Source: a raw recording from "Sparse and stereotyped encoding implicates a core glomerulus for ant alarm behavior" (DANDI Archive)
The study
The authors image odour-evoked calcium signals in the antennal lobe, the brain's first smell centre, of living clonal raider ants (Ooceraea biroi). They ask how alarm pheromones are represented across glomeruli and how alike this is between individuals. Alarm pheromones, general odorants and paraffin oil (negative control) were given.

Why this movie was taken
It is one recording of many, not chosen for what it shows. A worker, 97-104 days into adulthood, received the alarm pheromone 4-methyl-3-hexanol (3%) from 2.3 to 7.3 s. GCaMP6s, driven by ObirOrco-QF2 in olfactory sensory neurons, brightens as calcium rises in their axons. Two-photon imaging of the right lobe; up is lateral, right is anterior, though the picture may be rotated or mirrored. Left panel: fluorescence, with dim planes brightened. Right panel: rise over the first two volumes, black (0% or less) to white (+153%); falls are not shown. Each frame is a maximum projection of 8 of 33 planes, 35-140 µm deep, so depth is lost. Sideways shifts were corrected, but not depth drift or bleaching; movement or drift can give speckle, patches or bright edges. 40 frames, about 1.2 s apart, 0-47.18 s; 0.385 µm per pixel.

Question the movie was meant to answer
Does calcium change in the antennal lobe around the odour stimulus, and if so where, when and for how long?

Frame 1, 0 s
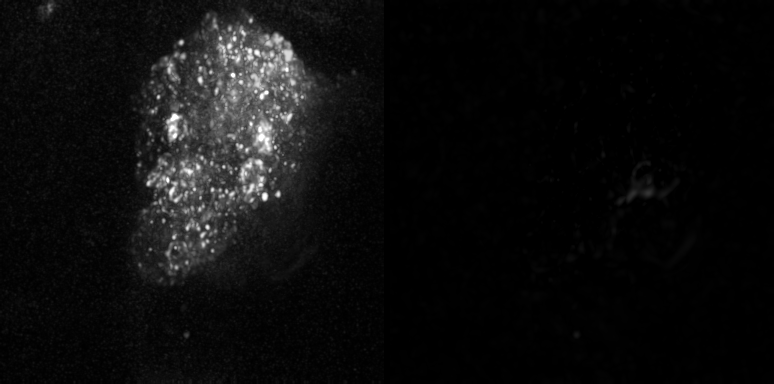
The film shows the right antennal lobe of a living clonal raider ant, seen through the axons of its olfactory sensory neurons. Their cell bodies sit in the antenna. Odorants open receptor channels containing Orco, spikes travel up the antennal nerve, and calcium enters the axon terminals, driving transmitter release onto projection neurons and local interneurons. In insects generally, neurons with the same receptor converge on one glomerulus, so an odour's identity is carried by which glomeruli become active. Ants have hundreds, and the experiment asks which of them 4-methyl-3-hexanol, an alarm pheromone, recruits and for how long.

The pheromone has not yet arrived, so the sensory axons are at rest. GCaMP6s already outlines the lobe because resting calcium and indicator content give it baseline fluorescence; the few brighter, rounded clusters among many puncta are probably glomeruli with more indicator or higher resting calcium, which brightness alone cannot separate. The change map is nearly empty except for faint arcs around a bright cluster at the lobe's anterior side and just beyond it. Since this volume is itself half of the baseline, they mean only that it differs slightly from the next one, through spontaneous activity or, given their rim-like shape, slight movement.

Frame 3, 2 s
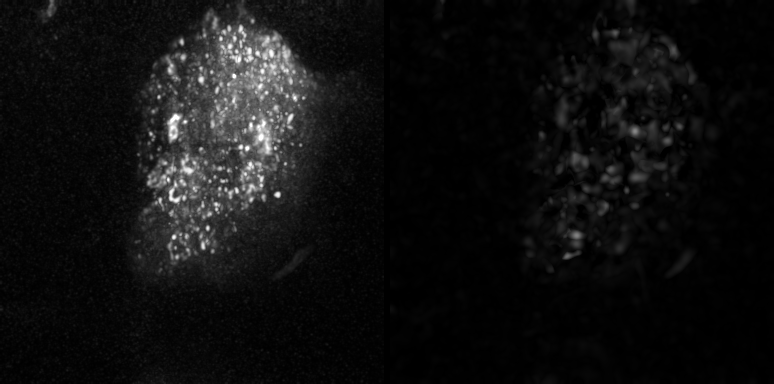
No clear odour response can be read from the sensory axons yet, and the tissue itself has probably moved. At 1 s the lobe was still near its resting level. In this volume, weak small patches of apparent rise are scattered over most of the lobe, without filling a distinct set of glomeruli.

At the same time, the bright cluster on the anterior side has lost much of its outline, a punctum beside it has vanished and the medial tip has faded. A streak beyond the lobe's anteromedial border has brightened too. Gains and losses together, reaching outside the lobe, fit the brain shifting in depth better than receptor-driven calcium entry.

The pheromone valve opens at 2.3 s, about when this volume was taken, and the vapour must still reach the antenna. An early response mixed into the speckle cannot be excluded; a true one should grow and hold within the same glomeruli.

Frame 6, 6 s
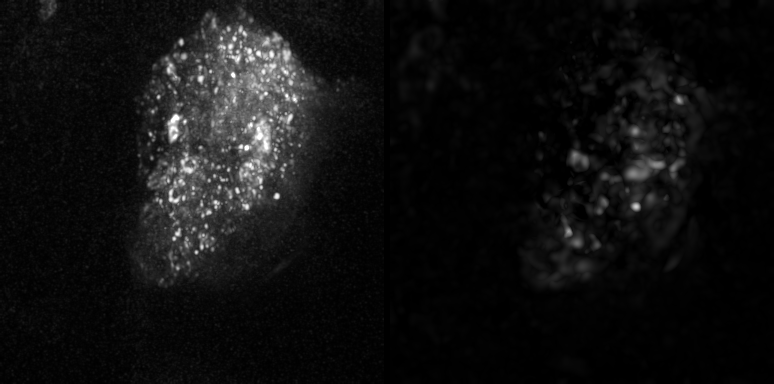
A few sites in the lobe now show a rise that outlasts a single volume, though the sensory axons do not yet give a secure odour response. With the pheromone on, a spot at the anteromedial edge brightens at 4 s, and a smaller one remains almost there at 5 and 6 s. By 5 s, a group of patches in the anterior-medial lobe and one rounded, glomerulus-like patch toward the posterior side have risen. At 6 s the anterior group persists in altered shape, while the posterior patch weakens.

Receptor-driven calcium entry in a few glomeruli would fit this timing. Against it, the posterior patch and parts of the anterior group appeared faintly at 2 s and faded at 4 s, so the brain may be returning to a similar depth. The medial tip also becomes clearer while the streak beyond the lobe fades, and faint rises lie outside the lobe. Probably movement contributes, perhaps with a weak response superimposed.

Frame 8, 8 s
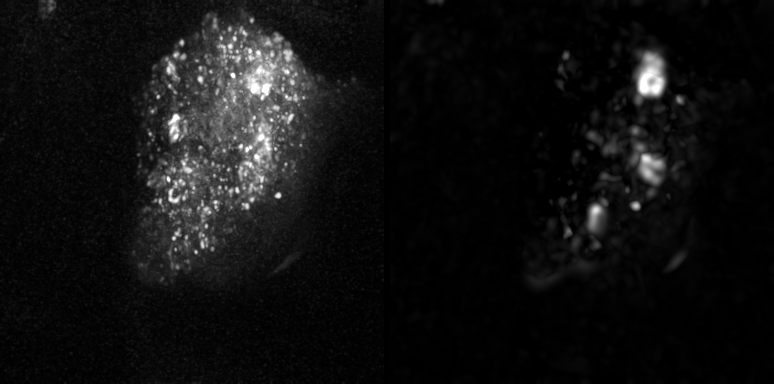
The sensory axons now probably show a sparse odour response, confined to about three compact, glomerulus-sized sites. At 7 s, as the pheromone pulse ends, a diffuse glow appears in the anterolateral lobe; by 8 s, just after the valve closes, it has become a strong, ring-shaped rise, plain in the fluorescence itself. A medial patch sharpens in the same volume, and a distinct patch appears on the anterior-medial side. Spikes opening calcium channels in terminals sharing a receptor would explain such local rises; vapour delivery and GCaMP6s kinetics probably add to the delay. In honeybees the axon branches keep mainly to the outer part of each glomerulus [PMC4148592], a possible reason for the ring.

The brightest patch at 7 s is probably not part of this response. It flares over the ring-shaped cluster of puncta seen at rest, 6-7 µm medial to the anterior-medial patch of 8 s, and fades within one volume, too fast for the slow GCaMP6s. As it goes the streak outside the lobe brightens, so terminals shifting in depth explain it better. The true anterior-medial onset is blurred by this movement.

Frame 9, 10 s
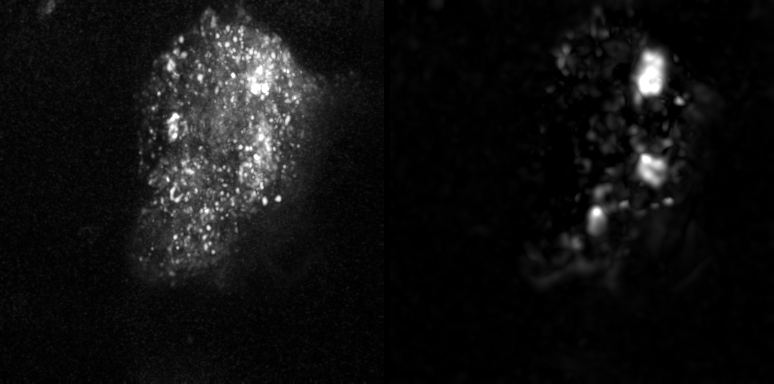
The same three glomerulus-sized sites stay active and strengthen, making a sparse sensory-axon response to the pheromone more convincing. The anterolateral site gains most in its lateral part, from about 60% to 95% above rest; the whole is roughly 19 by 10 µm, which could be one long glomerulus or two neighbours overlaid in the projection. The anterior-medial patch brightens with the same internal pattern, the medial patch holds with a brighter lateral end, and a weaker rise of about 35% joins it on its lateral side, possibly a fourth glomerulus. They persist although the streak beyond the lobe disappears and border puncta appear and vanish, so tissue movement alone explains them poorly.

The valve closed more than 2 s ago, so the response outlasts the nominal pulse. Lingering vapour, continued receptor firing, slow calcium clearance and slow GCaMP6s decay could all contribute, and this film cannot separate them. The ring's centre rises too but remains dimmer than its rim, which now exceeds the +153% the display can show. The ring therefore still fits terminals concentrated at a glomerular rim, or two sites side by side. Weak speckle elsewhere remains unreliable.

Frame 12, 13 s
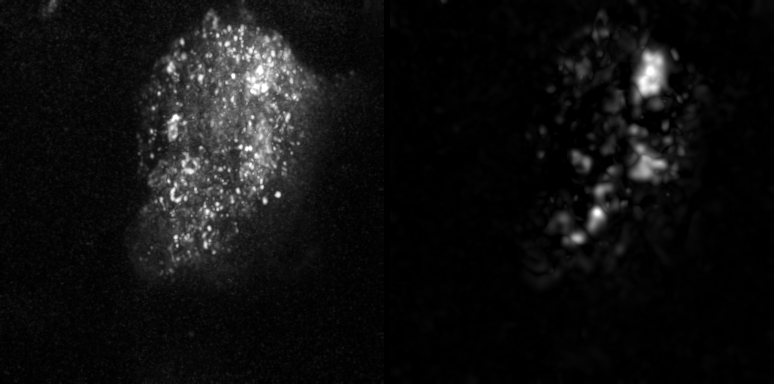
The sensory-axon response appears to have passed its peak, but calcium has not returned to rest almost 6 s after the valve closed. All three sites stay strong at 11 s. The anterolateral one then dims modestly while keeping its outline, which fits calcium being pumped out of the terminals faster than it enters. Such slow decline could reflect continued firing, lingering vapour or slow GCaMP6s decay.

The anterior-medial site falls more steeply from 12 s, whereas the medial patch changes little. Different receptor neurons may recover at different rates, but the anterior-medial patch also spreads and changes shape, so a depth shift probably contributes to its loss.

The weaker site on the lateral side of the medial patch holds at about 40% from 11 to 13 s, alongside the main sites, so a slow or weak odour response there is plausible. A spot on the posteromedial side also grows slightly. The rise toward the posterior side is different: it coincides with clustered puncta that become conspicuous in the fluorescence itself, favouring tissue moving into view over late recruitment.

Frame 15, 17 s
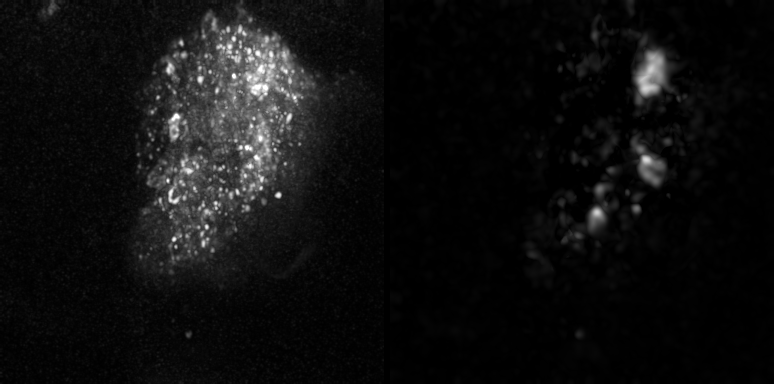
The sensory axons are recovering slowly: calcium is still raised in the same three sites almost 10 s after the valve closed. The anterolateral glomerulus or pair dims a little further while keeping its outline, and the medial patch fades gently with its lateral end still brightest. Probably calcium clearance now exceeds entry, although remaining vapour or firing could be slowing the decline, and bleaching may add to it.

The anterior-medial site is irregular and brighter again at 15 s, then by 16 s becomes a compact, rounded patch crossed by a darker band, and keeps that form at 17 s. The streak beyond the lobe's anteromedial border faintly reappears at the same time, so the brain has probably moved in depth again; this supports movement as the cause of the earlier spread, and the site's steep fall cannot be read as faster receptor recovery.

The late posterior rise largely disappears, which fits tissue that had moved into view. The weak site beside the medial patch instead falls to about half its peak, somewhat faster than the main sites. It may be a weak odour response fading with them, though movement could still contribute.

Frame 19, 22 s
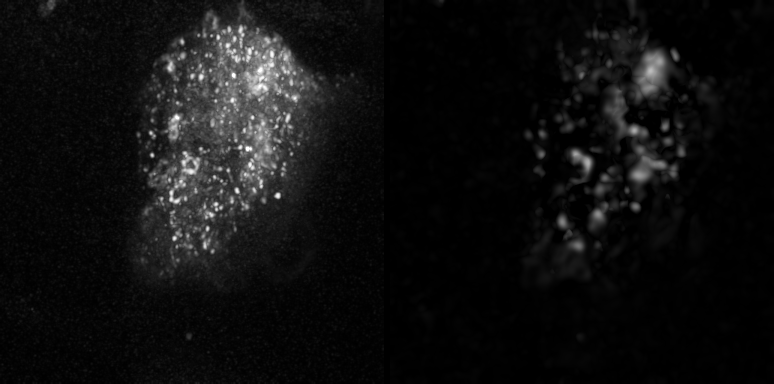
The sensory axons continue to recover, with calcium still raised almost 15 s after the valve closed. The anterolateral glomerulus or pair dims gradually within nearly the same outline, to about half its peak by 21-22 s, and the medial patch holds to 19 s before weakening. Calcium clearance and slow GCaMP6s decay would explain this, with bleaching or depth drift possibly adding to the loss.

The anterior-medial site loses its rounded form by 18 s, becomes branched at 19 s and fades. From 21 s the brightest signal here is a rounded patch about 7 µm further medial, where the brief flare of 7 s stood; it probably entered view by movement and does not report the site's recovery.

From 21 s, small rises also spread across the lobe, including its posterior border. The strongest of these is a hook beside the posterior side, where a ring of puncta emerges in the fluorescence itself. Meanwhile the streak beyond the lobe flares at 18 s and then fades. Renewed movement in depth explains this better than late glomerular recruitment, though a weak late response in the diffuse central patch cannot be excluded.

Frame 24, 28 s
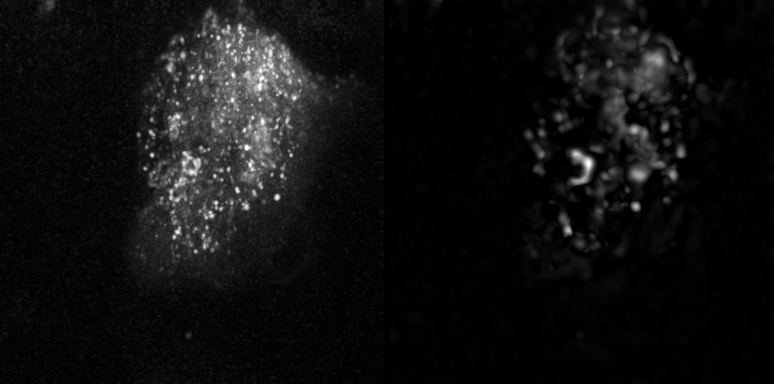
The odour-evoked calcium signal is fading in the sensory axons but is probably not gone about 20 s after the valve closed. The anterolateral glomerulus or pair still averages some 40% of its peak rise at 28 s, or about a quarter once the growing glow around it is allowed for; its outline is merging with that glow. Its fluorescence is within about 3% of rest, but the rest of the lobe has dimmed by about 9%, through bleaching or drift, which hides part of any remaining calcium. The medial patch becomes indistinct from about 25 s. Calcium clearance, with GCaMP6s decay behind it, fits this gradual fall.

The anterior-medial site itself sinks to about a third of its peak. The flare at 24 s, lost at 25 s and partly back at 27-28 s, belongs to the rounded patch medial to it. Terminals there probably move through the sampled planes, because the streak beyond the anteromedial border also comes and goes.

The posterior hook grows from 24 to 28 s. It stays a thin crescent along a cluster of puncta that itself changes shape, and thin arcs also sharpen along the lateral border. Sustained tissue displacement explains this better than a new glomerular response so late, although spontaneous activity cannot be excluded.

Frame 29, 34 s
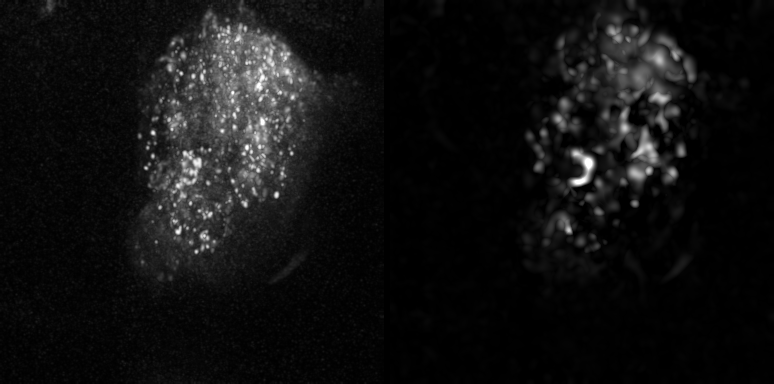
The sensory axons show no new odour response, and their recovery can no longer be followed cleanly. In the change map the anterolateral glomerulus or pair no longer fades: it stays a weak glow that merges with a broader low rise across the lateral lobe. Its fluorescence relative to the rest of the lobe still sinks, from about 13% above rest at 28 s to 8% at 34 s, so some calcium probably remains and is being cleared about 27 s after the valve closed. Because the glow is no longer confined to the original outline, displaced tissue could equally maintain part of it.

Near the anterior-medial site, a star-shaped rise appears at 30 s, is largely lost at 31 s and returns at 33-34 s. Such switching within one volume suits terminals shifting in and out of the sampled planes better than GCaMP6s, whose decay was slow here. The streak beyond the border also flickers, at 31 and 34 s, out of step with the star, so the brain probably moves even while a volume is being scanned.

The posterior hook strengthens slightly but keeps its crescent shape, still favouring sustained displacement.

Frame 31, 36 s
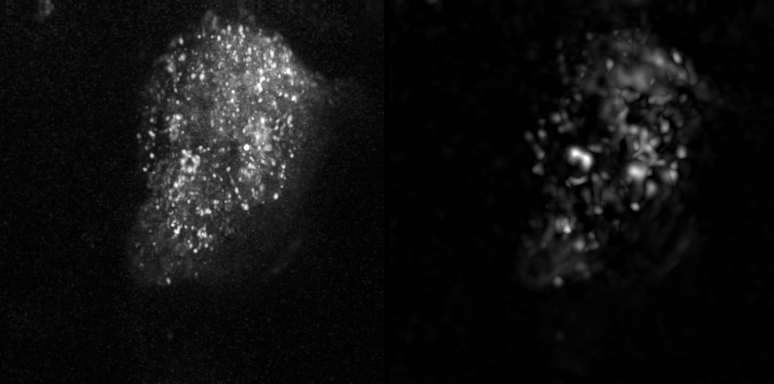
No new odour response emerges in the sensory axons almost 29 s after the valve closed; the brain has probably shifted again in depth. The posterior hook, which had kept its crescent form for several seconds, loses its lower limb by 35 s and contracts to a short, bright arc at 36 s, while the puncta beneath it rearrange into a small ring. Calcium decay within one glomerulus should dim it without redrawing its labelled terminals, so this supports displacement over spontaneous activity. The streak beyond the anteromedial border persists at 35 s and dims by about half at 36 s, as the medial tip becomes clearer.

The anterolateral glow holds at 35 s, then weakens and stays diffuse, so any residual calcium there cannot be separated from the shift. The star near the anterior-medial site breaks into fine branches, while the rounded patch on its medial side brightens a little. That patch lies beside, not within, the anterior-medial site that responded to the pheromone, and it is rising when odour-evoked calcium should be falling, so tissue displacement is the better explanation.

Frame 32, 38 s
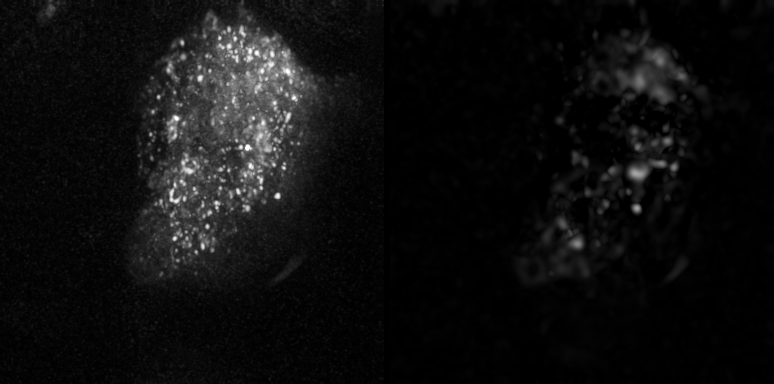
The sensory axons still show no new odour response about 30 s after the valve closed, and the posterior hook is now best dismissed as tissue displacement. It was the strongest apparent rise at 36 s, yet it is gone by 38 s, together with the ring of puncta beneath it. The odour-evoked signal took many seconds to fade, so GCaMP6s decay could hardly erase the hook this fast. The streak beyond the anteromedial border brightens at the same time and much of the scattered speckle drops out, so the brain has probably shifted in depth again.

Two rises survive this shift. The rounded patch medial to the former star persists, dimmer, while the star breaks into separate puncta. It lies outside the glomerulus that responded on the anterior-medial side, so its persistence says little about residual odour-evoked calcium. The anterolateral glow remains as a mottled rise across the lateral lobe; some calcium may linger there, but a lasting offset from the baseline depth could also maintain it.

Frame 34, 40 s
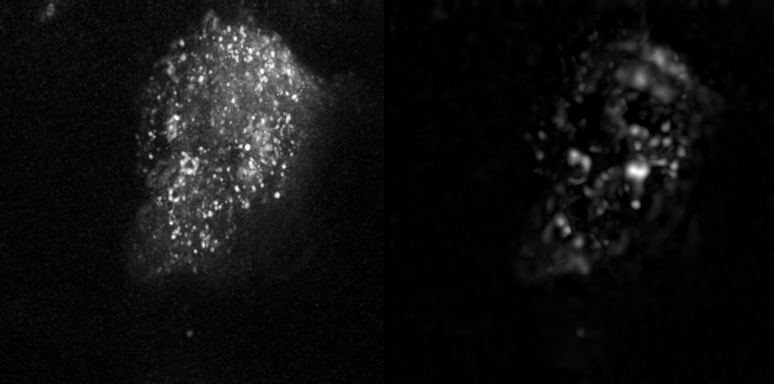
The brain has probably shifted in depth again, and the sensory axons give no secure sign of renewed odour activity about 32 s after the valve closed. The posterior hook, absent at 38 s, returns at 39 s and lengthens by 40 s as its ring of puncta reappears in the fluorescence. Meanwhile the streak beyond the anteromedial border almost vanishes, a faint spot emerges outside the lobe's medial side, and speckle returns across the lobe. This reversal repeats the opposite behaviour of hook and streak seen at 36-38 s, as expected if terminals move in and out of the sampled planes.

The rounded anterior-medial patch dims slightly at 39 s, then brightens sharply at 40 s within nearly the same outline. Residual odour-evoked calcium should only decline; spontaneous firing remains possible, but displacement is likelier, because the same patch flared and vanished at 7 and 24 s. The anterolateral glow stays diffuse and slightly brighter, so it no longer tracks recovery.

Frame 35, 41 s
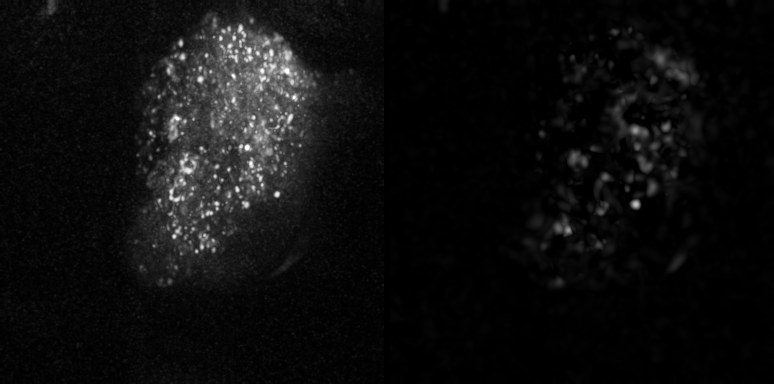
The sensory axons show no odour-related change almost 34 s after the valve closed; the brain has probably shifted in depth once more. The rounded anterior-medial patch, the strongest rise at 40 s, is lost within one volume, leaving small separate rises around its site, and the diffuse patch beneath it disappears from the fluorescence too. GCaMP6s took many seconds to fade after the odour, so neither clearing calcium nor a brief spontaneous burst would readily erase the patch this fast. This strengthens displacement as the cause of its flare.

The same shift brings back the streak beyond the anteromedial border, sharpens puncta at the medial tip, weakens the posterior hook and removes the spot outside the lobe's medial side. The anterolateral glow also dims abruptly and loses its inner part, so most of its late signal was probably displacement rather than lingering calcium. A compact punctum medial to the lost patch stays bright, but one punctum cannot show a glomerular response.

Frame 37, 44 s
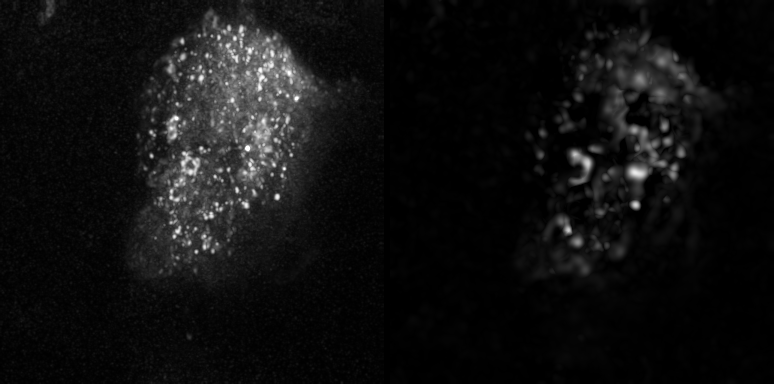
The sensory axons still show no secure odour activity more than 36 s after the valve closed; the brain has probably moved back toward the depth sampled at 40 s. The rounded anterior-medial patch, lost at 41 s, returns within one volume at 42 s and brightens further by 44 s. Terminals leaving and re-entering the sampled planes explain this better than calcium clearing and refilling, although repeated spontaneous firing in that glomerulus cannot be ruled out. The streak beyond the anteromedial border nearly vanishes as the spot outside the lobe's medial side reappears, so unrelated tissue changes too.

The posterior hook is only fragments at 42 s, then returns strongly at 44 s, as does the punctum medial to the patch. Hook and streak are therefore not strict opposites, as I had implied; probably structures at different depths enter one after another. The lateral glow broadens and spills past the anterior border, so it does not report a renewed glomerular response.

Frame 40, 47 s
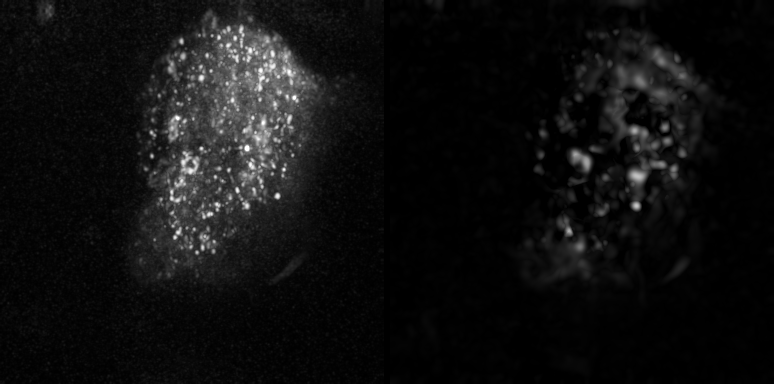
The film ends with the sensory axons showing no secure odour activity almost 40 s after the valve closed. The rounded anterior-medial patch dims sharply at 46 s and recovers at 47 s, while the punctum on its medial side stays bright; terminals shifting in depth still explain this better than calcium clearing and refilling within two volumes. The spot outside the lobe's medial side disappears at 46 s, and the posterior hook shrinks to a compact patch by 47 s. The streak beyond the anteromedial border now returns together with the patch, so its presence does not mark one fixed depth, as some earlier notes implied. The lateral glow stays diffuse.

Across the film, the best-supported response is sparse: calcium probably rose in three glomerulus-sized sites, with a weaker one beside the medial site, from about 7-8 s as the pulse ended. It was strongest around 10-11 s and fell to half in the anterolateral site by about 21 s. Its end remains uncertain, because movement and dimming of the lobe mask the last of the decline.

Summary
Odorants open Orco-containing receptor channels in the antenna, and spikes drive calcium into sensory-axon terminals in antennal lobe glomeruli. GCaMP6s reports this input, not the projection neurons' output. Before the pheromone arrived, the axons showed only baseline fluorescence, and scattered changes around 2 s were probably movement. During the pulse (2.3-7.3 s), weak rises at 4-6 s were ambiguous, and a bright anterior-medial flare at 7 s was probably displacement. At 7-8 s calcium probably rose in three glomerulus-sized sites: anterolateral first, then anterior-medial and medial, with a weaker site beside the medial one by 10 s. The signal was strongest around 10-11 s, after the valve closed. The anterolateral site, perhaps two glomeruli, fell to half by about 21 s and still held some 40% of its peak rise, or a quarter above its surroundings, at 28 s. The medial patch became indistinct by about 25 s. The anterior-medial site sank to about a third of its peak by 28 s, while a separate rounded patch 6-7 µm medial to it flared and vanished. From about 21 s, this patch, the hook, star and streak came and went as the brain probably shifted in depth, and no secure new odour response followed. Lingering vapour, continued firing, slow calcium clearance, GCaMP6s decay and bleaching could all have shaped the recovery.

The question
Yes, probably, with limits on timing. Calcium changes around the stimulus in about three compact sites, plus a weaker one, rather than across the lobe. The 0 s frame shows almost no rise; 7-8 s shows the response emerging, 10-11 s its peak and 12-28 s its decline. The anterolateral site is most convincing, because it brightens in the fluorescence itself and keeps its outline while fading. It exceeds the movement noise between 6 and 8.5 s; earlier entry elsewhere cannot be excluded, and the end cannot be fixed. A second trial of the same pheromone in this ant recruits the same sites with similar timing, whereas 4-methyl-3-heptanone leaves the anterolateral site near rest, so the response there is not a general effect of the airflow or of movement. In that ketone trial the rounded patch flares by 2-4 s and keeps flickering, as displaced tissue would. In related work on this species, alarm pheromones also activate only a few of about 500 glomeruli [PMC11265976]. No paraffin oil control was examined, and glomeruli in unsampled planes may also have responded.

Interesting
1. The response outlasts the pulse by over 10 s, halving about 11 s after its peak; the second trial and two other ants given this pheromone halve in about 7-12 s. GCaMP6s usually decays within a few seconds after brief activity, so lingering vapour or continued receptor firing may contribute. I am fairly sure of the persistence, unsure of the cause. Test: measure vapour at the antenna, record from sensilla and vary pulse length.

2. The anterolateral rise is ring-shaped at 8 s and its centre stays dimmer to about 14 s, although its brightest parts exceed the display's range at 8-13 s. Terminals may be concentrated at a glomerular rim, as in honeybees [PMC4148592], or two glomeruli may overlap, since the site is about 19 by 10 µm. Confidence is low. Test: image one plane quickly with a calcium-independent red marker and reconstruct the glomeruli.

3. Many bright puncta persist across the lobe at rest, whereas the anterolateral response is a broader neuropil glow. The puncta may be axonal swellings, or indicator accumulated in organelles and insensitive to calcium. I am sure they exist, unsure of their identity. Test: raise calcium with an ionophore, and co-label synaptic vesicles and lysosomes.

